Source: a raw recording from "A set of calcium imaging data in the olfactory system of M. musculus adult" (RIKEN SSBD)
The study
The authors use in vivo two-photon GCaMP imaging in adult mice to record olfactory sensory neuron (OSN) cell bodies, their axon terminals in olfactory bulb glomeruli, and mitral/tufted cells, comparing activity during nasal airflow and during odors.

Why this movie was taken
It is one of several repeat trials at different airflow rates in one olfactory bulb field (posterior2); this is rate 100 (probably mL/min), trial 3. GCaMP (variant not recorded) in OSN axon terminals is brighter when calcium rises. Both panels show the same 509 x 509 µm field, 1.99 µm per pixel. Left: fluorescence in gray, lightly smoothed. Right: dF/F against the mean of 0-9 s (4 µm blur): black no change, red +12%, yellow +32%, white +60% or more, blue -10%, cyan -20%. 104 frames, 0.429 s apart, 3-frame running mean, 0.0 to 44.2 s of a 45 s recording. Stimulus times are not recorded; onset near 13 s is only inferred from other trials of the series, and the end is unknown. No motion or bleaching correction; the scan is too slow to resolve sniffs, and fast flicker or banding may be aliasing. The recording was not chosen for its content and may be uneventful.

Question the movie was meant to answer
Does calcium signal in OSN axon terminals change during nasal airflow at this rate, and if so when and in which glomeruli?

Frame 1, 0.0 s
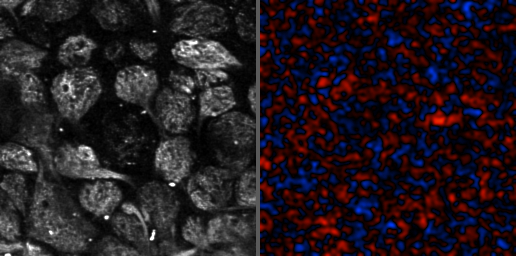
The olfactory sensory neurons (OSNs) end here, in the glomerular layer of the olfactory bulb, where their axons form the rounded, GCaMP-filled tufts of neuropil, mostly 60-100 µm across. Tapering strands running into some tufts are probably axon fascicles arriving from the nerve layer. From other work, each glomerulus gathers axons from OSNs expressing one odorant receptor, so each tuft is roughly one receptor channel. Spikes from the nose open presynaptic calcium channels, and the calcium entry both brightens GCaMP and drives glutamate release onto mitral, tufted and periglomerular cells, while local GABA and dopamine feed back to restrain it. Some OSNs are also known to respond to mechanical force through the cAMP cascade, so airflow without added odor could excite certain channels; this trial tests which ones.

For now the terminals sit near rest. Glomeruli differ in resting brightness, including one very dim one near the centre, but this may reflect GCaMP expression, axon density or depth as much as resting calcium. The dF/F map shows fine mixed rises and falls that do not follow glomerular outlines. One slightly stronger patch, at the edge of a right-central glomerulus, spills into the dim gap beside it, so it is more likely noise or slight tissue movement than terminal activation.

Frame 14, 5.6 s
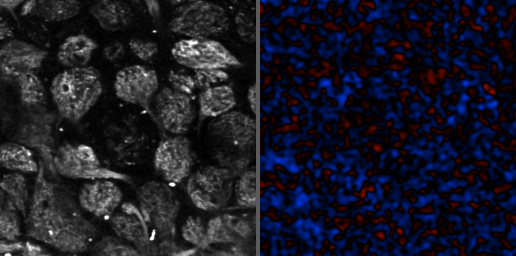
The OSN terminals are still at rest, and no receptor channel has switched on before the inferred airflow. Each glomerulus keeps its outline and brightness, and the stronger patch seen at 0.0 s fades within about 1.5 s, which fits noise or tissue movement rather than sustained presynaptic calcium entry.

The one shift is shallow and shared. Averaged over whole glomeruli, dF/F leans about 1-2% positive at about 1-2 s, then 1-2% negative by 5.6 s, with the largest dip, about 4%, in the lower left-edge glomerulus. The dip crosses several glomeruli and the gaps between them. A fall in firing of one OSN type should instead stay inside its own glomerulus. Small depth movement with breathing, blood-volume changes or the slow scan catching different breathing phases could probably cause it; a weak common drop in sniff-driven OSN input cannot be excluded. Because these seconds belong to the 0-9 s baseline, the dip also gives a measure of resting variation, a few percent per glomerulus, that a real airflow response must exceed.

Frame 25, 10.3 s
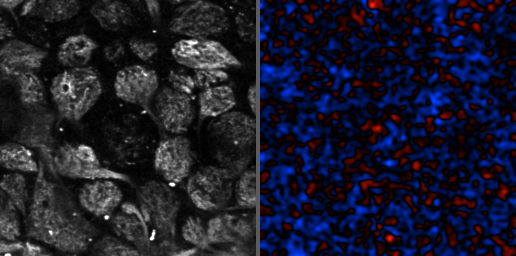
The OSN terminals stay at rest through the end of the baseline, and no glomerulus begins a sustained calcium rise. The shallow negative lean seen at 5.6 s in the lower left is back near zero by about 7.5 s, then returns weakly, by 2-3%, near 9.4-9.9 s. It therefore wanders rather than marking a lasting fall in OSN input or steady bleaching.

The nearest thing to a local signal is in the large glomerulus with the round hole, left of the dim central one. Specks around the hole brighten at 8.6-9.0 s, but that part gains only about 3% on average, the whole tuft does not change, and the rise is gone by 10.3 s. Slight tissue movement across the sharp edge of the hole would produce this, although a few terminals firing spontaneously cannot be ruled out. The small rise at the edge of the dim glomerulus at 10.3 s is probably noise exaggerated by its low baseline fluorescence.

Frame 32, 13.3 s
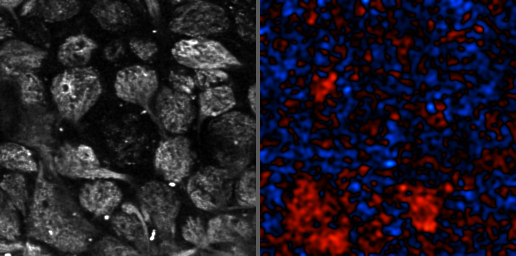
OSN terminals in two glomeruli now appear to switch on together, the first change here that follows glomerular outlines. By 13.3 s dF/F averages about 5-6% through the large triangular glomerulus at lower left and the dim, tapered one to its right, small but several times the resting variation. The round, brighter glomerulus between them stays near baseline, which argues against shared movement or blood-volume change. Calcium is probably entering the boutons as spikes arrive from two receptor populations.

The step appears within about one frame, with both near zero at 12.9 s; the running mean blurs onset by about a frame. It matches the inferred airflow onset, so mechanical excitation of these OSNs is plausible, but trace odor in the air or an altered sniff could do the same.

The partial rise in the holed glomerulus returns around its hole at 11.2 s and persists at about 5%. Because it starts earlier and fills only part of the tuft, it is probably local movement or spontaneous firing.

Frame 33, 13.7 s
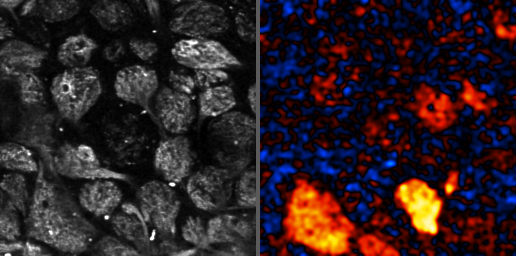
OSN terminals in the two leading glomeruli are now strongly activated, confirming the 13.3 s onset. Mean dF/F reaches about 20% in the triangular glomerulus and 32% in the tapered one, which also brightens visibly in raw fluorescence. Both signals fill their glomeruli and stop sharply at the edges, while the round one between them stays near baseline. Presynaptic calcium entry through whole receptor channels therefore explains this far better than tissue movement. The running mean may be softening a still faster step.

More channels join weakly: two right-central neighbours rise about 10%, as do glomeruli at the bottom and upper-right edges. Their later appearance may reflect weaker drive crossing the noise rather than slower onset. A narrow patch beside the tapered glomerulus rises about 17% but covers only its neighbour's margin, so its source is uncertain.

The partial signal in the holed glomerulus does not grow with the others, supporting a separate cause. Such selectivity fits receptor-dependent airflow sensitivity, but trace odor remains possible.

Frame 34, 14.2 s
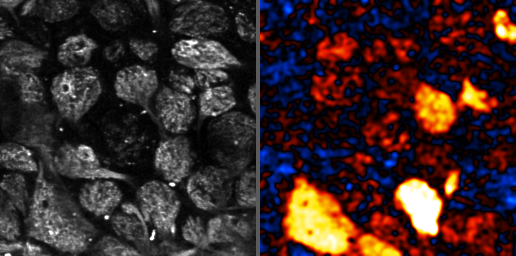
The OSN response is still building and more receptor channels are joining. dF/F passes 60%, the top of the scale, in most of the tapered glomerulus, and averages nearly 40% in the triangular one, so calcium is still entering these boutons faster than it is cleared. The two right-central glomeruli, only tentative at 13.7 s, now fill their outlines at about 25-30%, and the bottom and upper-right edge glomeruli reach about 27% and 35%, so all four are real responders.

A ringed glomerulus at upper left begins a weaker rise of about 10%. The holed and dim central glomeruli rise about 4%, which may be weak recruitment. The round glomerulus between the two leaders remains near baseline. In the opposite direction, terminals in a glomerulus cut by the right edge slip to about 6% below baseline and those in the lower left-edge glomerulus to about 4%, as reduced OSN firing or presynaptic inhibition would do.

This graded pattern probably reflects receptor-dependent sensitivity to airflow or trace odor, since a common drive or movement would not spare such close neighbours. The running mean spreads even an abrupt step over three frames, so small onset differences are uncertain.

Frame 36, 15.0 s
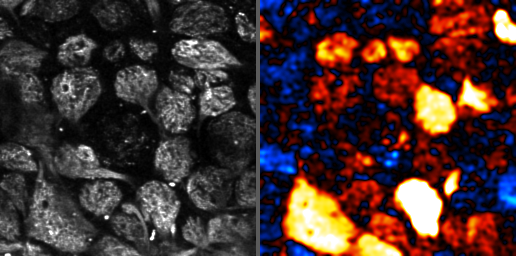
OSN terminals in a slower set of receptor channels are now filling with calcium while the early responders level off. The two small glomeruli beside the ringed one at upper left, near 5% at 14.2 s, climb to about 20% and 27%, and the ringed one, already rising, reaches about 20%. The triangular and right-central glomeruli gain most of their rise by 14.6 s, reaching roughly 45-50%, then change little, so calcium entry and clearance are probably nearing balance there. The tapered one exceeds the dF/F scale, but its raw fluorescence is still climbing to a peak here.

The lag of the small pair outlasts the running mean, so it is probably a real difference in kinetics, perhaps from weaker drive, slower transduction or later odorant arrival. The fasciculated, round and holed glomeruli rise by only about 5-7%. This is above their resting variation, so it may be weak recruitment, though a shared shift could add to it.

Dips reach about 8% in the lower left-edge glomerulus and 11% at the right edge. They began with the excitation and recur at the same time in other trials of this field, so stimulus-locked loss of OSN input or presynaptic inhibition is likelier than random movement or drift.

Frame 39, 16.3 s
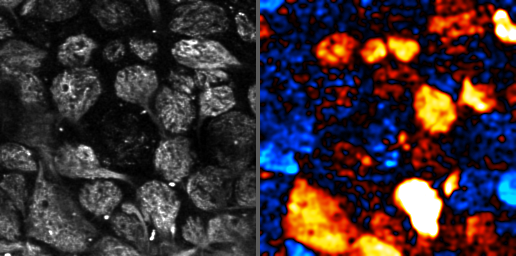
OSN terminals in the early-responding channels are already losing calcium while slower ones still gain it. Mean dF/F in the triangular glomerulus falls from 46% to 25%, so its balance at 15.0 s was only a brief peak. The right-central pair declines less, to about 30-38%. The two small upper-left glomeruli keep rising, to about 25% and 34%. The tapered one stays off the dF/F scale, but its raw fluorescence has passed a peak at about 15 s and is down by roughly a tenth. Because the time courses differ by channel, a simple stimulus end fits poorly. Adaptation of transduction in the nose, or GABA and dopamine feedback onto the boutons, could cut calcium entry.

The weak rises in the holed, round and fasciculated glomeruli fade to patches, making any recruitment there transient.

The dips deepen to about 12% in the lower left-edge glomerulus and 17% at the right edge, and largely follow glomerular outlines, which strengthens the case for reduced firing or presynaptic inhibition. A shallower fall of about 7% spreads through hazy tissue on the left. It has no tuft outline, so a blood-volume or depth change may contribute there.

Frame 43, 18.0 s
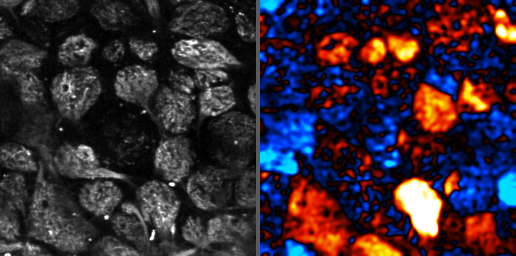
OSN terminals across most responding channels are losing calcium at channel-specific rates. The triangular glomerulus drops from about 25% to 11%, and the right-central pair from 30-38% to 20-26%. The tapered one remains above the dF/F scale, but its raw fluorescence keeps falling, while the two small upper-left glomeruli hold their signal. The ringed glomerulus rose with that pair but fades to a patchy 11% or so, so the three do not share one time course.

The triangular decline is gradual, roughly halving in 1.7 s. That is probably slower than calcium clearance and GCaMP unbinding alone would give, so calcium entry is more likely waning than shut off. OSN adaptation or presynaptic feedback still fits, but the unknown GCaMP variant limits this.

The lower left-edge glomerulus dips to about 15% below baseline and the right-edge one to the scale's floor of 20%. A new dip of about 9% fills the small tuft bordering the right-central responder. All three recur at the same time in other trials of this field, so they follow the stimulus. Lateral presynaptic inhibition or reduced OSN firing could cause them, although the small tuft shares an edge with a responder and may be partly displaced.

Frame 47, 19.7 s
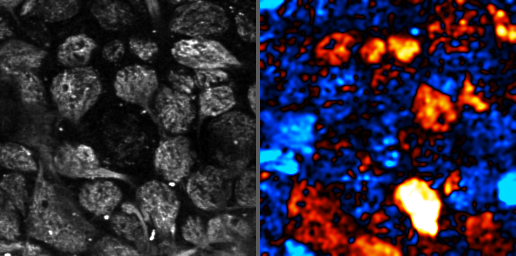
OSN terminals in the responding channels keep losing calcium, but the fall is slowing. The triangular glomerulus eases from about 11% to 7%, and the right-central pair to 16-18%, more patchily. The upper part and rim of the tapered glomerulus drop back within the scale while its core stays above 60%, the visible sign of a decline its raw fluorescence has shown since about 15 s. The two small upper-left glomeruli soften only slightly, and the ringed one is near 9%. A lingering response fits reduced but continuing spike input, as expected of adaptation or presynaptic feedback, better than a clean stop.

A shallow negative shift of 3-5% meanwhile spreads through the holed and round glomeruli, and the hazy tissue on the left, which has no clear glomerular outline, reaches about 14%. Vessels dilating near active glomeruli and absorbing light, or a small depth change, could produce this and may exaggerate the measured decay. The lower left-edge glomerulus, at about 16% below baseline, and the right-edge one, held at the 20% floor, are confined to tufts and remain better candidates for inhibition or reduced OSN firing.

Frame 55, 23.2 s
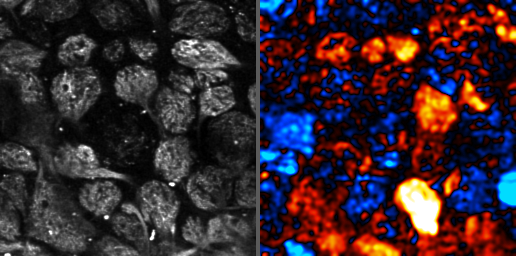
OSN terminals in most responding channels have stopped losing calcium and now hold a plateau about 10 s after onset. The right-central pair, patchy at 19.7 s, refills to about 20%; the triangular one reaches about 10% near 21 s, then eases to 8%. The tapered glomerulus keeps most of its core above 60%, with raw fluorescence only slightly lower than at 19.7 s, and the bottom-edge and upper-left channels change little. The upper-right edge channel still declines. Such persistence suggests that spikes still reach these boutons, with adaptation or feedback probably near a steady level, although slow clearance could contribute in the strongest channel.

The broad negative shift partly reverses: the holed glomerulus returns near baseline and the left-edge dip eases from about 16% to 11%. Bleaching should not recover this way, so movement or blood-volume change is likelier for the shared part, and its reversal may account for some of the right-central rebound. The right-edge glomerulus stays at the 20% floor, as sustained suppression would do. The round glomerulus averages about 5% below baseline. It dips at the same time in other trials at this rate, so weak suppression is possible, though blood-volume change could look alike.

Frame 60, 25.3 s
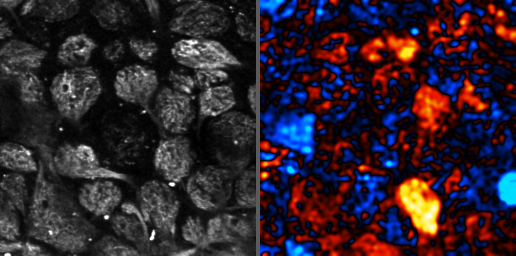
OSN terminals in nearly all responding channels are losing calcium again, ending the plateau. From about 24 s the tapered glomerulus drops out of its off-scale range, from the rim inward, and averages about 34% by 25.3 s. The right-central pair eases from 20% to 12%, the triangular one from 8% to 4%, and the bottom and upper-right edge channels fall to about 10%. The two small upper-left glomeruli weaken least.

Unlike the channel-specific decay at 16-18 s, this decline is nearly shared, which suggests less common drive. The tapered channel falls fastest at 24.5 s, and at the same time in every other trial examined in this field, including airflow rates 50 and 300. Airflow ending near 24 s is therefore the likeliest cause, although its timing is not recorded. The fall takes seconds, so calcium clearance or lingering input probably smooths it.

The lower left-edge glomerulus moves the other way: its dip of about 11% shrinks from 24 s and is gone by 25.3 s, with rises beside the last dips. Release from suppression would give this at stimulus end. The right-edge dip has not yet changed.

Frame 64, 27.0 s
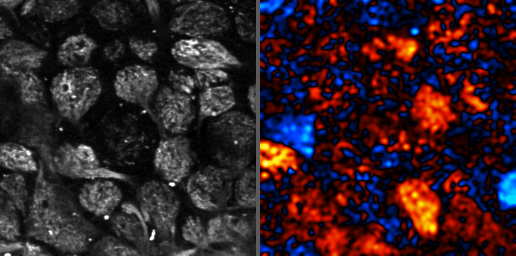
OSN terminals in the lower left-edge glomerulus now gain calcium while the tapered channel keeps losing it. From 25.7 s scattered rises merge until dF/F fills the visible part of the tuft, averaging about 23% by 27.0 s, and raw fluorescence brightens too. The same tuft was about 15% below baseline during the main response, so it swings from suppression to excitation. The sequence recurs at nearly the same time in the other trials at this airflow rate, which a chance depth shift at the field edge would not do.

The tapered glomerulus meanwhile falls from about 34% to 19%, so a general increase in drive cannot explain the new rise. The right-central and triangular channels change little. The right-edge dip leaves the scale's floor and eases towards 15%, and one at the bottom left fades.

Together these changes fit airflow ending near 24 s, with some channels released from suppression and one rebounding above baseline as an off response. The mechanism is a guess: rebound firing of these OSNs, loss of presynaptic inhibition, a changed sniff or late odorant arrival could each act on this receptor channel.

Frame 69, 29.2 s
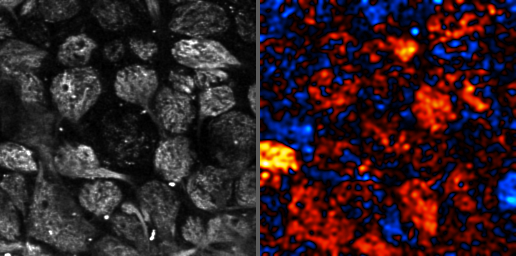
OSN terminals in the lower left-edge glomerulus keep gaining calcium, but more slowly, while the tapered channel runs down toward baseline. Mean dF/F in the left-edge tuft goes from about 23% to 30% and becomes more even, with nearly all of the gain before 28.8 s. The hazy dip beside it eases to about 7%; a simple sideways shift trading signal between the two should have deepened that dip, so calcium entry in one receptor channel is the likelier explanation.

The tapered glomerulus declines gradually from about 19% to 10%, more consistent with waning input or slow clearance in a heavily loaded terminal than with abrupt shutoff and fast clearance alone. The triangular one holds a low 6-7%, and the holed one turns weakly, patchily positive at about 4%. With the left dip easing too, the weak rise in the holed one may be shared upward drift rather than renewed firing.

The right-edge dip eases from about 15% to 10%, so release from suppression is under way but incomplete. A slight new dip beside the tapered glomerulus, near a curved fascicle, is ambiguous with movement.

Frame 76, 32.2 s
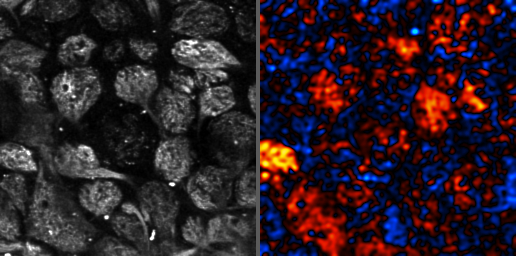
OSN terminals in the tapered glomerulus, the strongest responder, have cleared their calcium back to about baseline. Its signal of about 10% at 29.2 s halves by 30.9 s and only about 2% remains by 32.2 s, roughly 19 s after onset. The bottom-edge channel fades to about 6%. The right-central pair beside the tapered glomerulus still holds about 12%, so its OSNs probably keep some input. Peak size therefore does not predict which channel stays active longest, which is more consistent with channel-specific drive or adaptation than with one shared shutoff.

The left-edge terminals peak at about 31% near 30.5 s and slip to 25% by 32.2 s. An off response lasting this many seconds argues against a single brief burst. The triangular glomerulus stays near 6%.

The right-edge dip shrinks to about 6% and loses its clear outline, as fading suppression would do. The renewed patchy rise of about 6% in the holed glomerulus still covers only part of the tuft, so it remains ambiguous.

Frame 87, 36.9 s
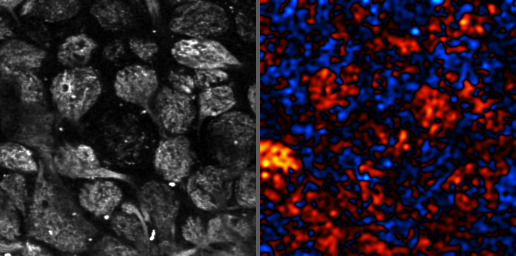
OSN terminals in the channels still active keep drifting back toward rest, more than 20 s after the inferred airflow onset. The triangular glomerulus goes from about 6% to 4% and keeps only scattered patches. The right-central pair eases from about 12% to 7%, and the small upper-left responder falls from about 14% to a weak 6%. Such slow decline probably reflects OSN input dwindling at channel-specific rates.

The left-edge terminals remain the most active, but they too lose calcium, from about 25% to 21%. More than 10 s above baseline makes one transient spike burst unlikely; a long off response with slowly waning firing fits better, and the other trials at this rate show the same slow fall.

Tissue displacement is real at least locally, though the whole field has moved by less than half a micrometre: a fascicle below the dim central glomerulus keeps a narrow dip with a rise along its upper side, as a small sideways shift would give. Weak patchy rises in the holed and lower-right glomeruli may therefore be movement. The dip beside the tapered glomerulus mostly fades, so it was not lasting suppression.

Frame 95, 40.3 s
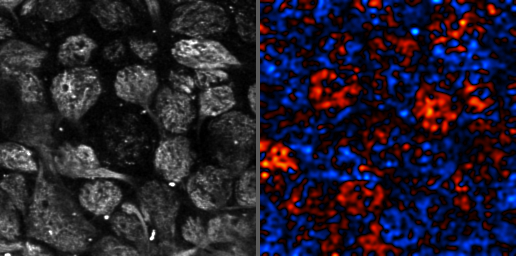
OSN terminals in the left-edge glomerulus are now losing calcium faster. Mean dF/F falls from about 21% to 11%, mostly before 39 s, then continues slowly. Nearby tissue changes by only 1-2%, so drift cannot account for the loss, and declining OSN input is the likelier cause.

The round glomerulus, which made only a small rise during the main response, gains a brief signal: about 5-7% fills most of its outline at 38.2-39.0 s, then turns patchier from 39.9 s. A short burst in that receptor population is possible. However, the rise has a straight upper edge beside a dip along the neighbouring fascicle, which suggests tissue movement during the scan contributes.

The right-central channel holds at about 8% and its smaller neighbour stays near 7%, so a little OSN input probably persists there. The holed glomerulus keeps a patchy 4%, only slightly above resting variation.

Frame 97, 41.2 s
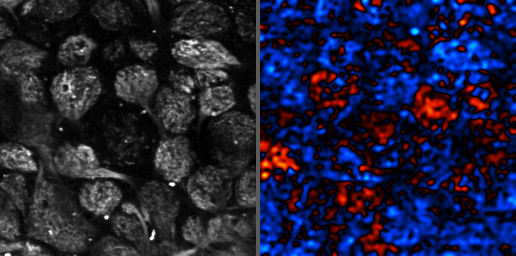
OSN terminals show no new activation here. Instead, many glomeruli dip together. Over about 1 s, dF/F slips to roughly 4-8% below baseline in the fasciculated glomerulus, the ringed one and, most strongly, the bright elongated one above the right-central responders, while the holed and round glomeruli lose part of their weak rises. Because the dip takes in responders and non-responders alike, a shared cause such as slight depth movement, blood-volume change or breathing phase is likelier than separate suppression of each channel, even where it exceeds the resting wander. A common drop in sniff-driven OSN input cannot be excluded, since the dips fill several tufts.

Against this fall, the right-central glomerulus keeps about 6% and the left-edge one about 10%, so some OSN input probably persists in both. The round glomerulus breaks up further, so its brief rise was not sustained firing. The faint positivity in the dim central glomerulus is unreliable given its low baseline fluorescence.

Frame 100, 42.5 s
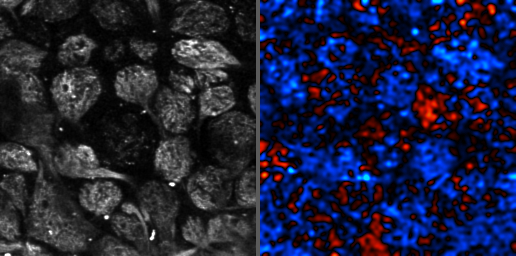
OSN terminals are mostly back at or slightly below rest, and the left-edge channel, the late responder, has nearly joined them. Its signal thins from about 10% to scattered patches averaging 2%, most of it by 42.0 s. The surrounding negative shift probably adds to this, but the loss continues the decline seen since 36.9 s, so waning OSN input remains likely.

The shared dip has not reversed and now also covers the glomerulus just right of the dim central one and the one feeding the bright fascicle below it, at about 6-7%. Because it takes in non-responders and stays under 10%, it still looks like slow depth or blood-volume drift rather than suppression. The fascicle keeps its paired rise and dip, so the tissue remains slightly displaced.

The round glomerulus is reduced to fragments, so its brief rise is over. The right-central channel alone still shows a cluster of positive patches in its tuft, averaging about 5% against the downward drift, which suggests a small residual input about 29 s after onset; its smaller neighbour is back near baseline.

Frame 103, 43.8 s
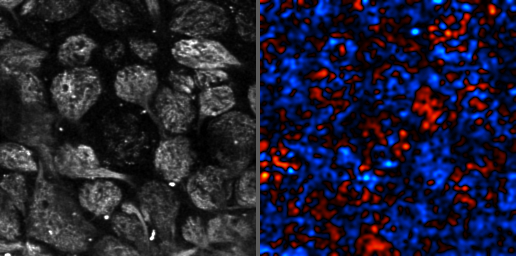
OSN terminals show no new activation as the recording nears its end, and the shared dip is now easing. From about 43.3 s the even negative shift breaks up in the elongated glomerulus above the right-central pair, which recovers from about 8% to 4% below baseline, and slightly in the ringed one, while scattered positive values return across the triangular one. Recovery within a few seconds in responders and non-responders alike argues against bleaching and fits slow depth or blood-volume wander. The glomerulus just right of the dim central one still dips by about 6%.

The right-central channel keeps an average of about 4% in broken patches and barely changed during this drift, so weak residual OSN input is possible. Terminals at the bottom edge, the earlier responder there, hold about 7% in part of their tuft, but this close to the field edge a depth shift is possible. The left-edge channel keeps only patches, so its decline has slowed.

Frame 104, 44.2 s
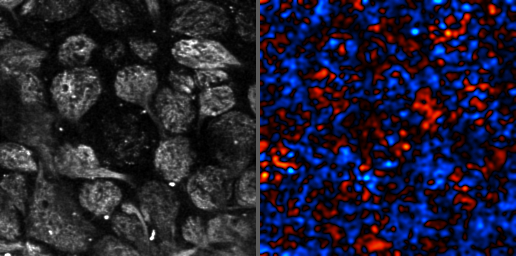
OSN terminals end the recording with no new activation, and the shared dip eases only slightly further. Small positive specks spread through several glomeruli, while the one just right of the dim central glomerulus stays about 5% negative. A small patch grows along the lower margin of the large dim glomerulus near the right edge, but the whole tuft averages about zero, so it is probably drift or noise. Neighbouring frames share most of their data through the running mean, so little change is expected over 0.4 s.

The right-central channel averages only about 4%, in a slightly narrower area, and the bottom-edge patch about 6%. Weak residual OSN input is possible in both but not secure.

Overall, a subset of receptor channels responded from about 13 s, with different peaks and decays, two edge glomeruli dipped during the response, one of these then rose after about 25 s, and most channels returned near rest. That selectivity fits receptor-dependent airflow sensitivity (PMC13116878), but trace odor or altered sniffing is not excluded.

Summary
OSNs expressing the same odorant receptor send their axons to shared glomeruli. Spikes arriving there open presynaptic calcium channels, so GCaMP brightening reports input to each receptor channel. Until about 13 s the terminals stayed near rest, with a shallow baseline wander of a few percent. At 13.3 s the triangular and tapered glomeruli switched on together. By 14.2 s the right-central pair and the bottom and upper-right edge channels had joined, and most of the tapered one exceeded 60%. The ringed upper-left glomerulus peaked near 15 s; its two small neighbours peaked later, at about 16-17 s. Meanwhile the lower left-edge and right-edge glomeruli fell about 16% and 20% below baseline. From about 15-16 s the responders lost calcium at different rates, probably through OSN adaptation or presynaptic feedback. A brief plateau near 23 s gave way to a nearly shared decline from about 24 s. The tapered channel reached baseline by 32.2 s. The left-edge glomerulus rose from its dip, crossed baseline at 25.3 s, peaked near 31% at 30.5 s, then declined slowly. By 44.2 s most terminals were near rest, with at most a few percent left in the right-central and bottom-edge channels.

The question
Terminal calcium clearly changes, and it does so selectively. The onset at 13.3 s and the filled outlines at 13.7-15.0 s show activation of the triangular, tapered and right-central glomeruli, the bottom and upper-right edge channels, and the upper-left group, while the round glomerulus between the two leaders gains only about 6%. The same glomeruli respond in the three other trials at this rate, starting at 13.3 s, so the map is reliable. The shared decline near 24 s also recurs, with the tapered channel falling fastest at 24.5 s in all six trials examined, at three rates; airflow probably ends then, making the later left-edge rise an off response. Stimulus times are not recorded, however, and airflow, trace odor and altered sniffing cannot be separated. Receptor-dependent mechanosensitivity is known from other work (PMC13116878). Single trials at rates 50 and 300 show many of the same channels, but cannot establish rate dependence.

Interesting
First, response strength and adaptation differ by channel. The triangular glomerulus fell from 46% to 11% between 15.0 and 18.0 s, while the tapered one stayed near or above the 60% limit until about 24 s, although its raw fluorescence had been declining since about 15 s. Receptor-specific adaptation or presynaptic inhibition could explain this. I am confident of the difference, not its cause. Timed airflow, then GABA-B and D2 receptor blockers, would test it.

Second, the left-edge glomerulus was suppressed during the response and rebounded afterwards, staying above baseline for more than 15 s. All four trials at this rate show this sequence, and one at rate 50; in one trial at rate 300 the dip was present but the rebound nearly absent. I am fairly confident it is neural and stimulus-locked. Rebound OSN firing, release from presynaptic inhibition or late odorant arrival could cause it. Varying airflow duration and rate, with a calcium-independent reference label and sniff recording, would separate these.

Third, the right-edge glomerulus began dipping at onset, sat at the scale's 20% floor from about 17 to 26 s, and mostly recovered by about 32 s. It repeats in every trial examined, while the field moved sideways by less than half a micrometre, so random movement is unlikely. Reduced OSN firing or lateral presynaptic inhibition is the likeliest cause, with moderate confidence, because blood-volume change may add to it, as probably in the hazy tissue on the left. Glutamate-release imaging with receptor blockers would help.

